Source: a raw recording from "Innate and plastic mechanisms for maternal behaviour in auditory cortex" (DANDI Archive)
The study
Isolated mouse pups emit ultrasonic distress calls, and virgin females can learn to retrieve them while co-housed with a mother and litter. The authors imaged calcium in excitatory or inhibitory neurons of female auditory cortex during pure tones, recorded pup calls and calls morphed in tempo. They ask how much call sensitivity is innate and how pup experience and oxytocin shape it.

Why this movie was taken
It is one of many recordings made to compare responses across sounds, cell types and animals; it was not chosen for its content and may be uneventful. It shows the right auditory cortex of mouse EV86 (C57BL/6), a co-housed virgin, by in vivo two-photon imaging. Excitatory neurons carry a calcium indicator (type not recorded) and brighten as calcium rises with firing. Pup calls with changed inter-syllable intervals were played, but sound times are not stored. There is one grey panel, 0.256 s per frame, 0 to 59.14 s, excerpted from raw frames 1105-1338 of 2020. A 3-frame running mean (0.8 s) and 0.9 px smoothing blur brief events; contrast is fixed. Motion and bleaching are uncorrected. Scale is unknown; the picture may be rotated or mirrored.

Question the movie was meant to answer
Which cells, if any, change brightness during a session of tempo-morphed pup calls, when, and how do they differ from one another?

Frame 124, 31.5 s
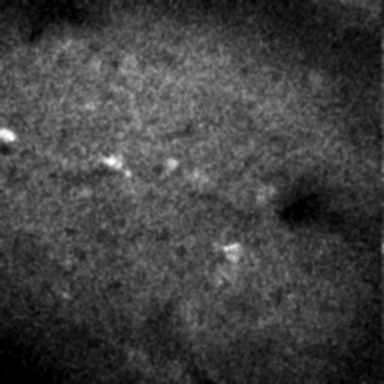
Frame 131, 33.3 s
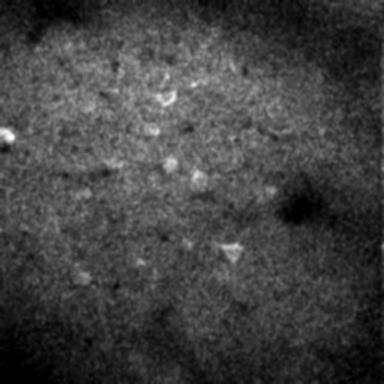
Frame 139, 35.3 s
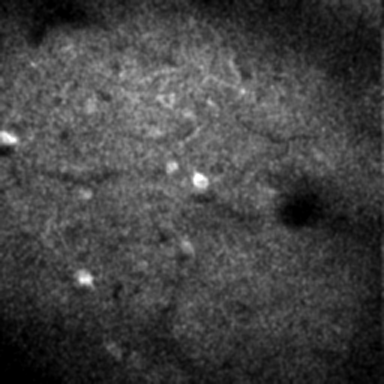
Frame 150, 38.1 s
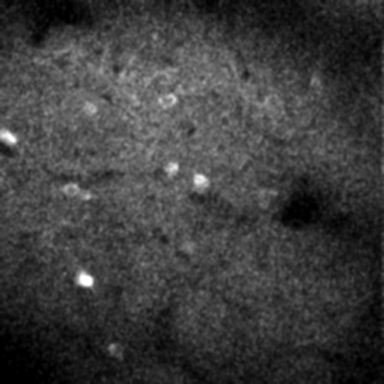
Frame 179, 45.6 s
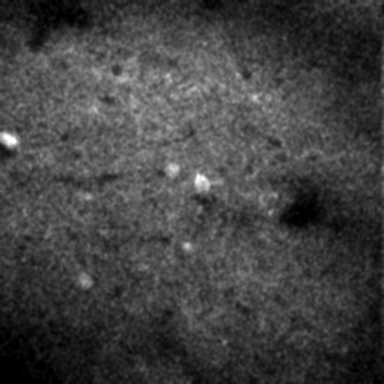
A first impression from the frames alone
Distant structures light up together three times, about 3.4 s apart. Seen: the ring-shaped soma is bright near 33.8, 37.1 and 40.5 s and weak between (35.3 and 38.1-38.7 s). The lower-left neuron, almost half the field away, shows a thin process at nearly the same moments: toward the upper left at 33.5-34.3 s, below at 37.1-37.6 s, upper left again at 40.5-40.7 s. The curved upper processes are clear at 37.1 and 40.5 s and faint at 38.1 s. The notes treat these as separate events. Inference: a repeated common input, possibly one per sound presentation, drives brief calcium entry in both places while the lower-left soma stays high. A slow depth oscillation that returns the same plane three times is the main alternative; the little-changed gap pattern argues against a large one. Three repeats are too few to establish a rhythm.

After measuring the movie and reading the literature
Two distant neurons flicker together, probably by chance
For about seven seconds, two well-separated neurons in a mouse's auditory cortex brightened at roughly the same three moments, but nearby fibres kept different times and the pair showed no link in a second film of the same spot, so coincidence between two ordinary active cells is the simplest reading.

The deciding test, aligning traces to sounds over the whole recording, cannot be run: sound times are not stored and only 232 of 2020 frames are here. What follows concerns one pair of neurons in one seven-second episode.

The first reader saw a ring-shaped neuron, curved fibres above it and a lower-left neuron's thin processes light up together three times, about 3.4 s apart, and proposed a shared repeated input.

Two of the four structures do this. The ring soma peaks at frames 133, 147 and 158. The lower-left neuron's upper process has its only strong peaks of the clip at 133, 147 and 161, and a hand-drawn path beats nearly all displaced copies (p 0.0025). The rises are real; running averages cannot make rises 11-14 frames apart. Coupling is another matter. Two later process peaks placed at random would match the ring this well 5-10% of the time, and correlation tests reach p 0.05-0.08.

The rest does not stand. Ring intervals are 3.6 and 2.8 s. The curved fibres follow each other, not the ring (detrended r 0.08-0.21). The lower process is marginal. The lower-left soma is not steady but rises again at 142, 148 and 160.

Other cells do not join in: new onsets in 3, 1 and 1 of 25 cells at the three events. Three at once is unremarkable across this clip (p 0.93), so I withdraw the idea that the first event was a population burst. No 3.4 s rhythm appears in onsets or neuropil.

In a tone recording of the same field the pair is unrelated (r 0.07; 0.04 detrended), while the lower-left process follows its soma (r 0.58) and the arcs follow each other (r 0.51). Ring activity there is weak, just two small events, so a call-specific link is not excluded. No other opened movie shows these cells.

Depth motion is an unlikely main cause: sharpness of fixed structure is low at the third event. It has small maxima near the first two, so a minor contribution there remains possible.

Inference: the process reports its own neuron's strongest firing, as known for cortical dendrites (PMC6974354), and two active neurons overlapped by coincidence or weak shared drive. Correlated, variable firing of scattered auditory-cortex cells is described (PMC6737089). Nothing is left as new beyond one uncontrolled example. The source paper could not be opened.

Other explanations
1. Repeated common input, one per sound (about 15%). Needed tests: sound alignment (cannot be run); regular interval (came out against: 3.6 then 2.8 s); recruitment of other cells (against: 3, 1, 1 of 25); population rhythm (against: onset autocorrelation -0.17 at lag 13; 1.2% of 0.08-0.6 Hz neuropil power at 3.0-3.8 s). For: both neurons rise three times within 0.8 s.
2. Non-periodic coupling or shared tuning (about 15%). For: suggestive r 0.64-0.68. Against: r 0.07 in tones; detrended r 0.15 in the rest of the main clip. Weak tests: the ring is nearly silent in both (two small events in tones).
3. Depth or lateral motion (about 5%). Against: static-structure slope is at a local low (1.00) at frame 159; r with ring 0.29 (slope, p 0.104) and -0.03 (structure correlation); the metrics do fall clearly at frames 80-95. For: slope has local maxima at 132 and 145, close to the first two events, so a small focus contribution to those two is not fully excluded. It would have to affect the ring and process but not the arcs or other cells.
4. Ring and arcs as one neuron: detrended r 0.08-0.21 in the main movie, raw r 0.04-0.16 in tones. Unlikely, not excluded for a dendrite fed from outside the plane.
DISPLAY PROCESSING: the 3-frame mean and blur correlate noise over 1-2 frames (0.59, 0.17, then negative), so they can shift a peak by about a frame and widen it, but cannot make rises 11-14 frames apart in two places. A single plane hides where processes go. The 232-frame excerpt cannot have created the rises, but it limits the count to one episode.

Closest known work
Nearest: PMC6737089 (passages opened): two-photon imaging of awake mouse A1; irregular cells with heavy-tailed pairwise correlations in ongoing and evoked activity, taken as common input. Same: sparse distant cells sometimes active together. Differs: many cells, known sounds, spike inference. Left as new: nothing beyond one uncontrolled example.
PMC12685297 (passages opened): repeats of a sound activate differing, spatially mingled ensembles; differs in tones and holographic stimulation.
PMC6974354 (passages opened): dendritic signals follow somatic ones, about 40% of somatic events fade toward the tuft, sibling branches r 0.92; V1 layer 5, faster imaging.
PMC6664352 (passages opened): review of dendritic calcium from back-propagating spikes.
PMC7318612 (passages opened): depth motion can create false changes in two-photon traces.
PMC13321355 (passages opened): pup-call responses brain-wide after maternal experience; no pair timing.
PMC8354639 (search listing only): signal and noise correlation method.

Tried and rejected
A population burst at the first event, my earlier reading: 3 of 25 cells, not unusual across the clip (p 0.93); withdrawn. A 3.4 s rhythm. Depth oscillation as the main cause. Arcs as ring dendrites. Selection bias: re-tested with a hand-drawn path and an ROI from the first event only. The distant-pair screen found ring peaks 133, 147, 157 but only 142 and 161 for the lower-left soma, so its zero for the main clip reflects poor sensitivity to plateau-like cells and is not evidence against the pair. Two alignment methods failed to place rec_15980630 on this field (r -0.06; 0.15, a check, where the same matching gives 0.94 for rec_15980633).

